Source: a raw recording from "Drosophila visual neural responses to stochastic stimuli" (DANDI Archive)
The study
The authors image neurons of the motion-detection circuit in the optic lobe of living fruit flies viewing visual stimuli. They alter ion channel expression in single cell types to ask how the timing of excitatory and inhibitory inputs sets the speed tuning of motion detection. Tm3 is an excitatory medulla input to T4, the direction-selective cell for moving light edges.

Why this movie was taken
It is one of many recordings of input-neuron responses, here from a female control fly with no manipulation listed; other files in the set come from flies with RNAi against the potassium channel slowpoke in Tm3. Tm3 axons carry GCaMP6f (brighter when calcium rises), imaged by two-photon microscopy at 930 nm, in one fluorescence panel. The clip is a 59.69 s excerpt of a longer session: 195 frames, each averaging 4 raw frames, about 0.31 s apart (assuming the stated 13 Hz), so faster changes are blurred. Visual stimuli were used, but what was shown during this clip is not stored. Horizontal stripes or uniform background flicker are probably stray stimulus light. Frames appear already motion-corrected, so black margins or jumps can occur; light smoothing, fixed contrast, no bleaching correction. Scale and orientation are not recorded. The clip was not chosen for its content and may be uneventful.

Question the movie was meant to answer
Does calcium in control Tm3 axons change over time during a visual-stimulus session, and if so where and how fast?

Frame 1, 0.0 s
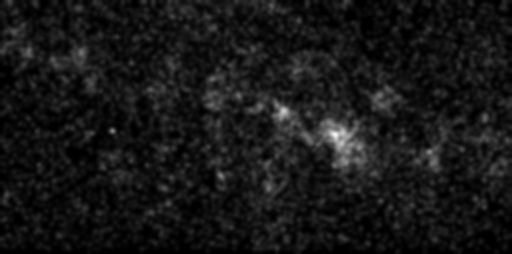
Tm3 neurons are columnar cells that carry brightness-increase (ON) signals through the fly's medulla. From other work, photoreceptors release histamine when light rises, which hyperpolarizes lamina cell L1 [PMC4739767]. L1 then releases less inhibitory glutamate, and Tm3 depolarizes, although a GABA pathway also contributes [PMC6845231]. Calcium enters Tm3 terminals through voltage-gated channels and triggers acetylcholine release onto T4 dendrites in layer M10. T4 compares this excitation with differently timed inputs from neighbouring columns, so how quickly Tm3 rises and recovers helps set the speed of motion T4 prefers. Slowpoke, a calcium-activated potassium channel, probably helps end each depolarization; this fly, with no listed manipulation, provides the normal reference. GCaMP6f reports terminal calcium, but its own decay and the averaging over about 0.31 s will blur fast responses.

At the start, a few Tm3 processes stand out from a dim, noisy field. The strongest signal comes from a lumpy cluster, probably swollen synaptic terminals, with a smaller varicosity nearby that a faint neurite may join to it. Weaker patches to either side may be terminals of other columns. One frame cannot show whether the bright cluster is active, expresses more indicator, or simply lies in better focus, so this pattern is only a baseline for the comparisons ahead.

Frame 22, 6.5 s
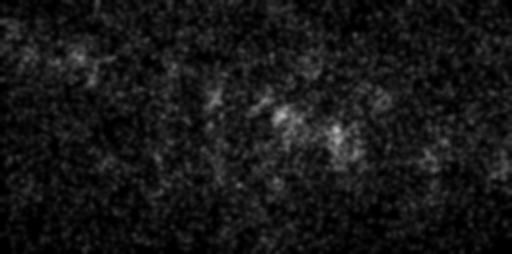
Calcium in the large terminal cluster probably fell from a raised level and then partly recovered. Its GCaMP6f signal halves between 0.9 and 1.2 s, is weakest near 2.2 s, stays low to about 4.6 s, and climbs again from 4.9 to 6.5 s without regaining its starting brightness. The smaller varicosity follows a different course: it flickers without a clear fall until 1.5 s, is weak from about 2 to 4.6 s, and recovers by 4.9 s, when its core outshines the cluster. This changing ratio argues against a uniform change in illumination or steady expression differences, and fits terminals driven differently as light changes at their own points in visual space.

Pumps and exchangers clearing calcium, plus indicator decay, could account for the fall within about a second, perhaps as a response that began before the clip was ending. A corrected shift accompanies the fall, and a patch beside the cluster fades and returns with it, so focus may contribute. The cluster nevertheless stays dim after the shift relaxes at 2.5 s, which favours a real calcium fall. Without the stimulus record, these changes cannot be called ON responses.

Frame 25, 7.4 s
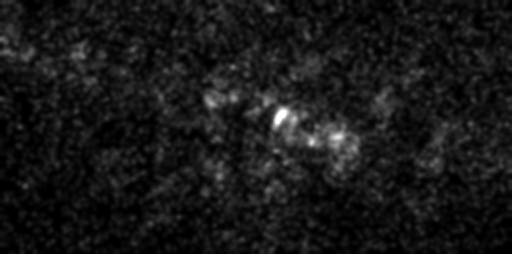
Calcium probably surged in several Tm3 terminals together and then began to clear. GCaMP6f signal jumps within one frame at 6.8 s in the brightest terminal group, its thin links and the swellings on both sides. It is still high at 7.1 s, and most of it has fallen by 7.4 s. Unlike the earlier changes, which differed between sites, this shared onset suggests a common drive to several columns, perhaps a brightness increase over a wide area that relieved L1's inhibition of Tm3.

Decay is uneven: one compact swelling stays bright while its neighbours and links dim. It may have taken in more calcium, cleared it more slowly or received longer drive. Slowpoke could help end the depolarization, but this frame rate cannot separate that from calcium removal and indicator decay.

The background also brightens briefly, and margins at 6.8 and 7.1 s indicate a corrected shift, so stray light or a focus change may contribute. Stray light alone would not pick out the terminals so strongly.

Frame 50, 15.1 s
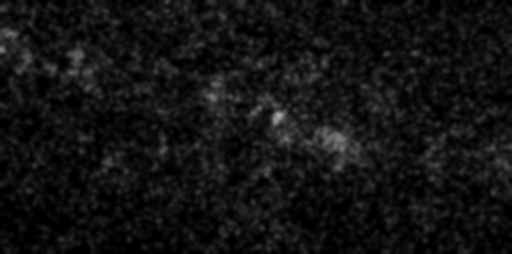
Calcium surges twice more in the Tm3 terminals before they settle, so the surge at 6.8 s opens a bout of activity lasting about 5 s. The first surge has cleared by 8.3 s. By 8.9 s the compact swelling, the broad cluster, the link between them and nearby varicosities are almost as bright again, and they decay over about 1 s. At 11.4 s the swelling and link jump once more within a single frame, with a smaller rise in the cluster, and fade within another second. From 12.3 s to 15.1 s the terminals stay low, with changes close to the noise.

Renewed calcium entry, probably from repeated depolarization as light fluctuates, explains these separate peaks better than slow clearance, because GCaMP6f itself normally decays within about a second. The near-full strength of the second surge argues against bleaching or strong adaptation, and the unequal third suggests that drive differs between sites. Little corrected shift accompanies either peak, so movement is an unlikely cause. The faint terminals far away on the swelling's side stay steady throughout, which argues against a field-wide change in light or focus. The swelling's changing outline still allows small local focus shifts.

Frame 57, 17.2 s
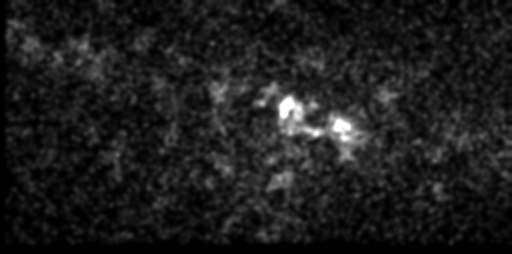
Calcium probably surges again in neighbouring Tm3 terminals, in the same abrupt way as at 6.8 s. The compact swelling and the broad cluster stay weak until about 16 s, and the swelling creeps up slightly by 16.6 to 16.9 s. At 17.2 s both brighten about twofold within one 0.31 s frame, along with the thin process that seems to link them. Such a rise fits fast calcium entry through voltage-gated channels, with GCaMP6f following. Its recovery has yet to be seen.

Faint terminals beyond the cluster also brighten about twofold, whereas those far away on the swelling's side barely change. These silent terminals may serve columns that receive no drive, or lie in poorer focus. The surge comes 10.4 s after the previous bout began and about 5 s after it ended, which could reflect a recurring stimulus, but two bouts cannot establish a rhythm.

A corrected shift coincides with the surge, and a patch below the swelling brightens too. That patch also brightened with the terminals at 8.9 and 11.4 s, when there was little shift, so it probably shares their drive. Movement may still add to the size of this rise.

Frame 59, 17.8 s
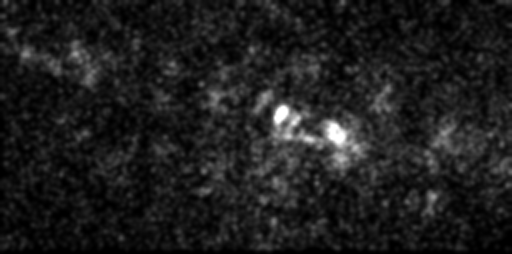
Calcium in the broad cluster stays at its peak for at least 0.6 s after the surge, while the compact swelling has already begun to clear. At 17.8 s the cluster's GCaMP6f signal is undiminished, but the swelling as a whole has lost about a third of its rise. Its core still looks full because the fixed contrast clips it, while the lobe beside it fades; the thin link weakens only slightly. By this delay the first surge had lost about 60 to 70% of its rise in both groups, so these terminals may be receiving longer drive. The difference between the two sites fits drive that ends earlier at the swelling, or calcium that is cleared from it sooner.

The corrected shift almost fully relaxes by 17.8 s, yet the main terminals and the patch below the swelling remain bright. Faint terminals beyond the cluster are at their brightest. A real calcium rise across neighbouring terminals is therefore more likely than tissue moving into focus.

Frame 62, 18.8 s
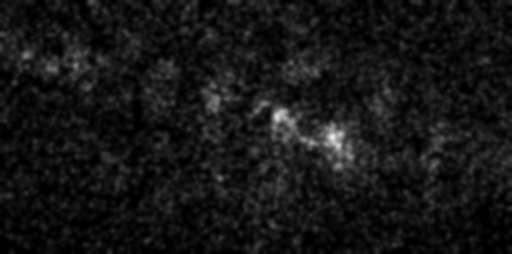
Calcium in both main Tm3 terminal groups is now clearing, ending the second bout's opening surge about 1.5 s after it began. The compact swelling falls first: its GCaMP6f signal has lost about half its rise by 18.2 s and is much weaker by 18.5 s. The broad cluster keeps a bright core until 18.5 s, then drops clearly by 18.8 s. Pumps and exchangers probably remove the calcium once entry stops, and slowpoke may help by repolarizing the terminal, though the slow indicator hides how quickly the drive ended.

After the surge at 6.8 s the compact swelling outlasted its neighbours, but here the cluster does. That reversal weakens my earlier suggestion that the swelling simply clears calcium more slowly, and favours drive that differs between sites and events. The thin link is still visible at 18.8 s, so it is not emptied sooner than the larger terminals. Faint terminals beyond the cluster lose more than half their signal along with it, so they took part in this surge. Those far away on the swelling's side return to their usual level, but a local focus change could still shape the decay.

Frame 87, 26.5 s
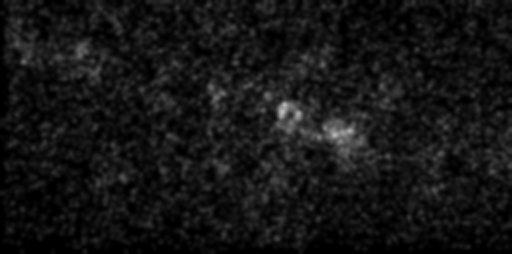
Calcium surges again in the main Tm3 terminals about 3.4 s after the second bout began, and only then settles to a low level. The compact swelling and link start to brighten at 20.0 s, and by 20.6 s GCaMP6f in the swelling, link and broad cluster has returned almost to the level of the opening surge. All remain bright at 20.9 s, drop sharply at 21.2 s and are near baseline by about 22 s. The swelling leads the cluster by about one frame, which again suggests that drive differs between sites. Together with the repeated peaks between 6.8 and 12 s, this late surge indicates bouts of activity lasting about 5 s rather than isolated surges. Fluctuating light, relieving and restoring L1's inhibition of Tm3, could produce such peaks.

From 22 to 26.5 s the terminals stay near baseline, so the drive is probably absent for about 5 s. The late surge has no large corrected shift, whereas a clear shift at 26.5 s brings no brightening; both favour calcium over movement. At 26.2 and 26.5 s the swelling looks like a ring, as it partly did at 21.2 s. Cytosolic indicator may surround an organelle, or the axon may curl around another process.

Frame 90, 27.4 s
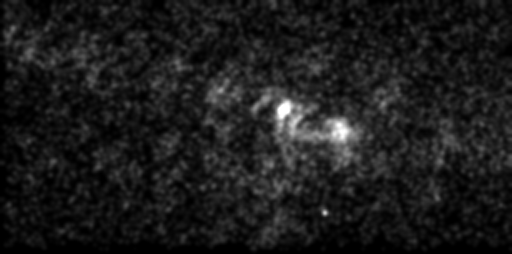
A third bout of activity opens at 26.8 s, as calcium surges through the Tm3 terminals, and the first peak is already clearing by 27.4 s. Within one frame GCaMP6f brightens in the compact swelling, the broad cluster, the link between them and the neighbouring varicosities. Fainter sites well beyond those varicosities brighten too, as they did at 6.8 s but hardly at 17.2 s, so recruitment varies between bouts. The most distant terminals on that side show no lasting rise. Intervals of about 10.4 and 9.6 s between bout onsets now favour a recurring drive, probably a repeated visual stimulus, though its timing remains unknown.

The varicosities and slanting process fade first, while one side of the swelling and the cluster's core stay bright. About half of the swelling's rise remains after 0.6 s, between the faster first and slower second surge, so duration varies, perhaps with drive. The swelling shows a hollow arch at 27.1 s, supporting a real ring-like or curled structure.

A corrected shift accompanies this surge and eases as the signal falls, so movement may add to it. However, the shift began at 26.5 s without brightening, so movement is unlikely to be the main cause.

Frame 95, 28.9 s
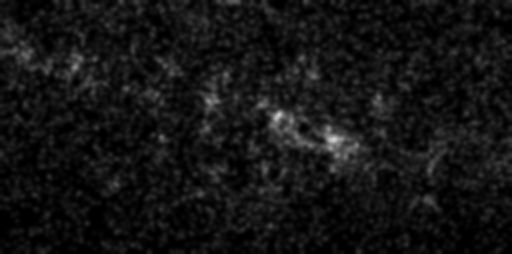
Calcium in the main Tm3 terminals clears in steps. GCaMP6f in the compact swelling and broad cluster falls by 28.0 s, partly rebounds at 28.3 s, most clearly in the cluster, then weakens through 28.6 s to a low level at 28.9 s. Pumps and exchangers probably remove the calcium between bouts of entry, and a brief renewed depolarization could explain the rebound, which also appears in the patch below the swelling and in faint terminals beyond the cluster. It comes 1.5 s after this bout opened, whereas renewed surges followed the first two onsets by about 2.1 and 3.4 s, so the fluctuation within a bout is not fixed in time.

The swelling forms an arch at 27.7 s and a dim ring at 28.9 s, when thin curved processes also appear beyond the cluster. The main terminals dim while these emerge and the corrected shift relaxes, so the focal plane may have moved, and some of the last drop may not be calcium. Faint terminals far away on the swelling's side persist, which argues against a field-wide loss of signal.

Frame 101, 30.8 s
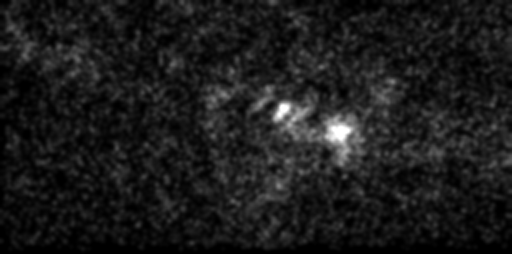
Calcium is probably rising again in the main Tm3 terminals, this time in stages rather than as one abrupt surge. GCaMP6f is lowest at 29.2 s. The compact swelling then strengthens along one edge by 30.2 s, the broad cluster builds over the same second, and both brighten sharply at 30.8 s. Continued entry through voltage-gated channels, outpacing pumps and exchangers, could produce this climb. The link, the patch below the swelling and a faint patch beside the cluster rise as well, so several neighbouring sites share the drive.

The rise peaks 4.0 s after the third bout began. The first bout had a late peak at 4.6 s and the second at 3.4 s, so late surges appear to belong to each bout rather than to a separate rhythm. A stimulus that fluctuates for several seconds could produce them.

The thin curved processes seen at 28.9 s fade early, so part of the initial recovery may be a return of focus. A small corrected shift accompanies the last step and may add to it, but the gradual climb across several sites favours calcium.

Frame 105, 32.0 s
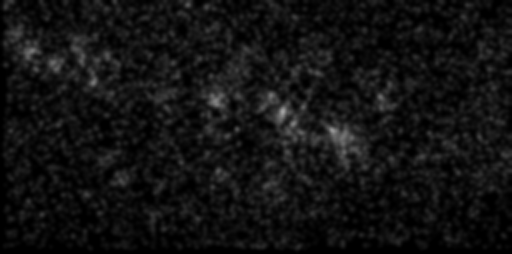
Calcium in the two main Tm3 terminal groups eases only partly over about 0.6 s, then clears from both together. GCaMP6f stays bright in the compact swelling and the broad cluster through 31.4 s, drops sharply in both by 31.7 s and is weak by 32.0 s. This shared fall suggests that drive to both sites ended at nearly the same time, perhaps as local light dimmed and L1's glutamate again inhibited Tm3. Pumps and exchangers could then lower calcium this fast, with slowpoke possibly speeding repolarization. The terminals reach their low level about 5 s after the third bout opened, as they did in the first two bouts, so the drive probably lasts about 5 s each time.

The swelling shows an arch at 31.1 s, so the hollow structure recurs at high as well as low signal. The corrected shift seen at 30.8 s is gone at 31.1 s while the terminals are still bright, which favours calcium over movement. By 32.0 s the cluster has become a faint streak, and the terminals far away on the swelling's side look slightly clearer. That argues against a field-wide loss of signal, but a small shift at 32.0 s may exaggerate the last step.

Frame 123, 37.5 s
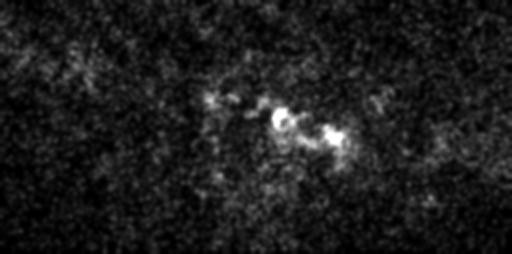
A fourth bout opens as calcium rises across the main Tm3 terminals after about 5 s near its low level. GCaMP6f is lowest from 32.0 to 33.5 s, recovers slightly by 33.8 s and then only fluctuates through 36.6 s. The compact swelling brightens first, at 36.9 s, and strongly by 37.2 s; the broad cluster reaches full brightness only at 37.5 s, when the link and nearby varicosities are also bright. This rise over two to three frames is slower than the earlier one-frame onsets, and the staggered order fits sites receiving different light changes. The onset comes 10.1 s after the third bout began, which strengthens the case for a recurring drive that relieves L1's inhibition of several columns.

Faint terminals beyond the cluster brighten about twofold, while those far away on the swelling's side show only one brief fluctuation, so drive or focus still differs across the field.

A corrected shift appears at 36.6 s, before any brightening, and is gone by 37.2 s while the signal is still climbing. Movement therefore cannot explain the main rise, although it may mark the fly reacting to the same event. The swelling's clear hollow again supports a real ring-like or curled structure.

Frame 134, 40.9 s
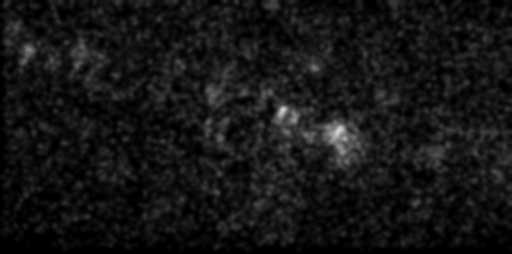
Calcium in the main Tm3 terminals stays moderately raised for about 3 s after the fourth bout's opening peak, with dips and renewed rises, and only then begins to clear. GCaMP6f in the varicosities and link weakens first, by 38.2 s, while both main groups stay bright. The swelling then drops sharply by 38.8 s, rebounds strongly by 39.4 s and holds a lower level to 40.6 s. The broad cluster dips less, rebounds at 39.1 s and again at 40.3 s. Both groups dim at 40.9 s. Repeated depolarization, perhaps from fluctuating light, could reopen calcium channels before pumps and exchangers finish clearing the earlier load. The dip is deepest in the swelling here, whereas the rebound was clearest in the cluster after the third opening, so again neither site is consistently the slower one.

The background falls by 38.2 s while the main terminals stay bright, so stray light contributed little to their signal. However, the swelling loses its hollow outline at 38.8 s and regains it afterwards, so a brief focus shift could explain part of the dip and rebound.

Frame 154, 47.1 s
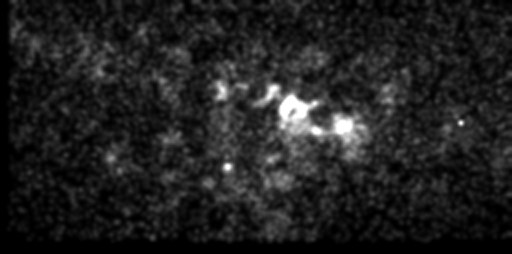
A fifth bout opens as calcium surges again in the main Tm3 terminals, after settling from the fourth. The broad cluster brightens once more at 41.5 s, and both groups are low by 42.2 s, again about 5 s after their bout began. GCaMP6f recovers modestly in both at 44.0 s and slips back, mainly in the cluster. At 46.8 s the swelling and slanting process double their signal and the cluster and link rise, and by 47.1 s the ring-shaped swelling, the cluster's core, the beaded link and the neighbouring processes are all very bright. Bout onsets now fall roughly 9.6 to 10.4 s apart across five bouts, which strongly favours an external, recurring drive, probably a stimulus that releases several columns from L1's inhibition. The strong response also shows that neither bleaching nor adaptation has silenced these terminals.

A large corrected shift appears only at 47.1 s, one frame after the signal had already risen, so calcium entry explains the onset better than arrival from another depth. The patch below the swelling and small separate varicosities also brighten, and faint terminals beyond the cluster rise modestly. Those far away on the swelling's side do not, so the drive is shared only by part of the field.

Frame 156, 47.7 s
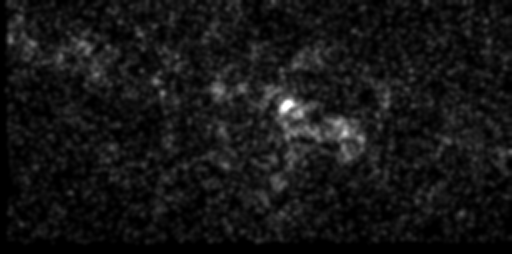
Calcium in the Tm3 terminals is clearing quickly from the fifth bout's opening surge, within about 0.6 s of the brightest frame. By 47.4 s the varicosities lose about half of their GCaMP6f rise and the slanting process about 40%, while the swelling thins to an arch with a small separate spot and the cluster keeps a bright core. By 47.7 s the core has collapsed into a dim patch close to its low level, and only one side of the swelling stays strong. Pumps and exchangers probably lower calcium once drive ends, with slowpoke possibly helping repolarization. That side, as after the third opening, may hold more calcium or indicator, although fixed contrast also makes the brightest part seem to last longest.

The decline resembles the first opening surge more than the prolonged second. The corrected shift stays large through these frames while the signal falls, so the fall is not simply a return to the old position. Faint loops emerge in the cluster, however, so a depth change may exaggerate its drop. Faint terminals far away on the swelling's side persist, which argues against a field-wide loss of signal.

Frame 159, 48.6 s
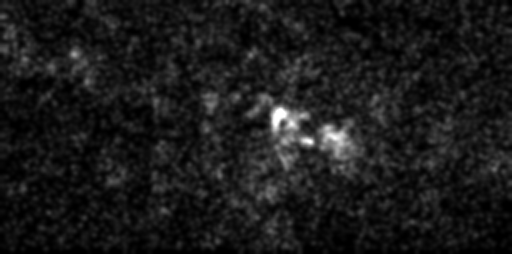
Calcium in the main Tm3 terminals rises again before the fifth bout's opening surge has cleared, then stays raised for at least 0.6 s. GCaMP6f rebounds within one frame at 48.0 s in the compact swelling, the cluster's core, the link and the slanting process. The slanting process fades by 48.3 s, but the swelling remains a bright arch at 48.6 s, when one bead of the link is brighter and the cluster's signal is broader and less peaked. A second depolarization could reopen calcium channels in these neighbouring sites. Like the surge at 8.9 s, this rebound is shared, so drive common to both main groups is likely.

Faint terminals beyond the cluster also regain signal at 48.0 s, while those far away on the swelling's side do not, which argues against a general brightening. The cluster's faint loops vanish as the signal returns, so the dip at 47.7 s may have been partly a brief focus change. The large corrected shift relaxes by 48.6 s, yet the terminals stay bright, so movement does not account for the sustained rise.

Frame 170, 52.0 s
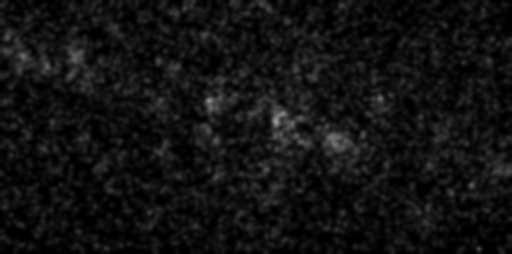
Calcium in the main Tm3 terminals peaks once more in the cluster, eases only partly, jumps again, and then clears. GCaMP6f in the cluster reaches its highest level since the opening surge at 48.9 s, and both groups have weakened by 49.2 s but stay moderately bright through 50.5 s. By 50.8 s the swelling, the link and the cluster's core have all brightened sharply; they fall together by 51.4 s and are weak at 52.0 s. Repeated depolarization probably reopens calcium channels before pumps and exchangers restore the low level, keeping these terminals active for about 5 s, as in the earlier bouts.

The last jump comes 4.0 s after this bout opened. Late peaks also came about 3.4 to 4.6 s into each of the first three bouts, and the cluster rose again about 3.4 s into the fourth, so renewed drive late in the bout is common. The swelling's ring was already in place at 50.5 s and the jump has no large corrected shift, both of which favour calcium entry. The patch below the swelling brightens with it, as it has in most surges, and so probably shares the drive. Terminals far away on the swelling's side persist at 52.0 s, so the final drop is not field-wide.

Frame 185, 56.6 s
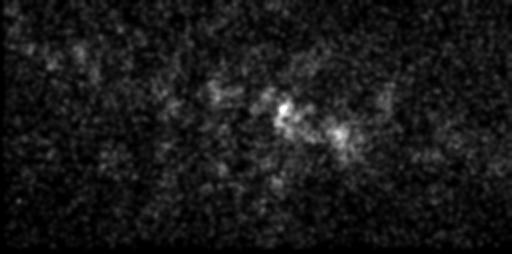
A sixth bout opens with a calcium rise in the main Tm3 terminals at 56.6 s. Until then the terminals stay near their low level: the cluster's GCaMP6f is lowest at 52.0 s, recovers modestly to about 54 s and then slips back, while the swelling fluctuates weakly. Within one frame, between 56.3 and 56.6 s, the swelling, the cluster, the link and nearby varicosities brighten together, 9.8 s after the fifth bout began. This repeat further supports a recurring external drive, probably light changes that release several columns from L1's inhibition and open calcium channels in their terminals. The quiet interval of about 5 s again matches the earlier ones. Whether the signal has peaked is not yet clear.

The swelling's hollow outline and the cluster were already in place at 56.0 s, and a margin at 55.1 s marks a corrected shift without a surge; both favour calcium entry. A shift also accompanies the rise at 56.6 s, so movement may add to it. The patch below the swelling and faint terminals beyond the cluster strengthen, while those far away on the swelling's side do not, as in the earlier bouts.

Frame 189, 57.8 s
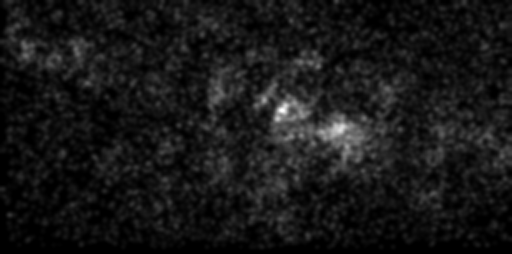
Calcium in the Tm3 terminals peaks in the sixth bout's opening surge and is partly cleared about a second later. The rise at 56.6 s was only its start: GCaMP6f jumps by 56.9 s in the compact swelling, a short side process, the link, the cluster's core and the slanting process, 9.8 s after the bright frame of the fifth bout. Most of these stay high at 57.2 s. The slanting process then nearly vanishes and the link weakens by 57.5 s, while one side of the swelling and the whole cluster stay bright. By 57.8 s the swelling keeps about a third of its rise and the cluster more than half, as pumps and exchangers probably remove calcium once drive ends. The cluster outlasts the swelling here, as it did after the second opening.

Faint terminals beyond the cluster rise and fall with this surge, whereas those far away on the swelling's side do not. The corrected shift grows together with the signal, so movement could add to the peak. However, most of the shift persists at 57.5 to 57.8 s while the signal is already falling, which favours calcium as the main cause.

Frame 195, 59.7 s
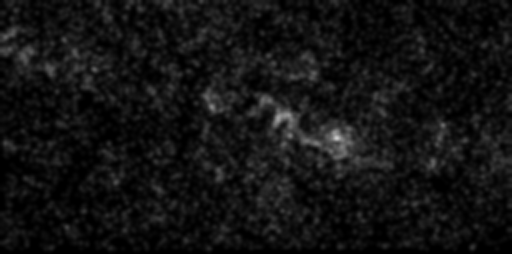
Calcium in the main Tm3 terminals rises once more before the sixth bout's opening surge has cleared, then falls to a low level. GCaMP6f weakens in both groups at 58.2 s, then jumps within one frame at 58.5 s in both and in the link, most strongly in the cluster, with almost no corrected shift. The cluster keeps a bright core through 59.1 s, and both groups dim by 59.7 s. A renewed rise has now followed each opening, by about 1.2 to 3.4 s. That variable delay fits a drive that fluctuates within each bout, or renewed depolarization within the circuit, with pumps and exchangers restoring low calcium in between. The clip ends about 3 s into this bout, so a later peak could still follow.

At 59.7 s a thin strand appears continuous from swelling to cluster, so they may belong to one axon, although a focus change could have revealed it. Overall, calcium here rises within one to three frames, and clustered surges over about 5 s alternate with about 5 s near baseline. This favours a recurring stimulus, but the missing stimulus record leaves the cause unproven.

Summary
Tm3 neurons carry brightness increases to T4 motion detectors. From other work, light hyperpolarizes L1, which reduces its glutamate release and helps free Tm3 from inhibition; a GABA pathway also contributes [PMC6845231]. Tm3 then depolarizes, calcium enters its terminals through voltage-gated channels, and acetylcholine is released. Pumps and exchangers restore low calcium, and slowpoke probably helps repolarize the cell.

Here, GCaMP6f first fell and partly recovered in the main cluster (0 to 6.5 s). Six bouts then brightened the compact swelling, broad cluster and link together, opening at 6.8, 17.2, 26.8, 36.9, 46.8 and 56.6 s, or 9.6 to 10.4 s apart. Each of the first five lasted about 5 s and contained several surges, including strong ones at 8.9, 11.4 and 20.6 s and later rises at 30.8 and 50.8 s. About 5 s near baseline separated them. Signal in the swelling rose about three- to fourfold at most bout peaks. Varicosities, a patch below the swelling and faint terminals beyond the cluster joined in, but faint terminals far away on the swelling's side never showed a lasting rise. The clip ends 3 s into the sixth bout, with the main terminals dim and a thin strand between them.

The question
The movie answers this largely. Calcium very probably changes, mainly in the compact swelling, the broad cluster and their link, in bouts of about 5 s that recur about every 10 s. Rises take one to three frames (about 0.3 to 0.9 s), and single surges lose most of their signal in about 0.6 to 1.5 s, but averaging and indicator kinetics hide the true speed. Corrected shifts accompany most bout openings and may add to their size. Movement is not the main cause: the surges at 8.9, 11.4, 20.6, 50.8 and 58.5 s had little shift, shifts in quiet periods brought no surge, and at 36.9 s the shift ended before the signal peaked. A recurrence near 10 s also appears in recordings from other flies of this dataset, clearly in two with slowpoke RNAi and weakly in another control, which favours a shared stimulus schedule. Without the stimulus record it still cannot be called an ON response, and this clip alone says nothing about slowpoke.

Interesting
Renewed surges followed every bout opening, at variable delays of about 1.2 to 3.4 s. They could reflect a stimulus that fluctuates within each bout, or renewed circuit depolarization. I am fairly sure they occur, but unsure of the cause. Single light steps with faster imaging and a calcium-insensitive red marker would separate stimulus, circuit and movement.

The swelling outlasted the cluster after some surges but not others (47.7 s against 18.5 s), and led it by about half a second at 36.9 s. This suggests that local drive, rather than a fixed clearance rate, sets timing and duration. My confidence is low to moderate, because focus also changed. Mapping each terminal's receptive field, with volumetric imaging, would test it.

The swelling repeatedly appeared as an arch or ring, both in surges and at rest. The axon may curl around a partner, or cytosolic indicator may surround an organelle. I am fairly sure of the hollow outline, but unsure what it is. Membrane and mitochondrial markers, or comparison with electron-microscopy reconstructions, could identify it.

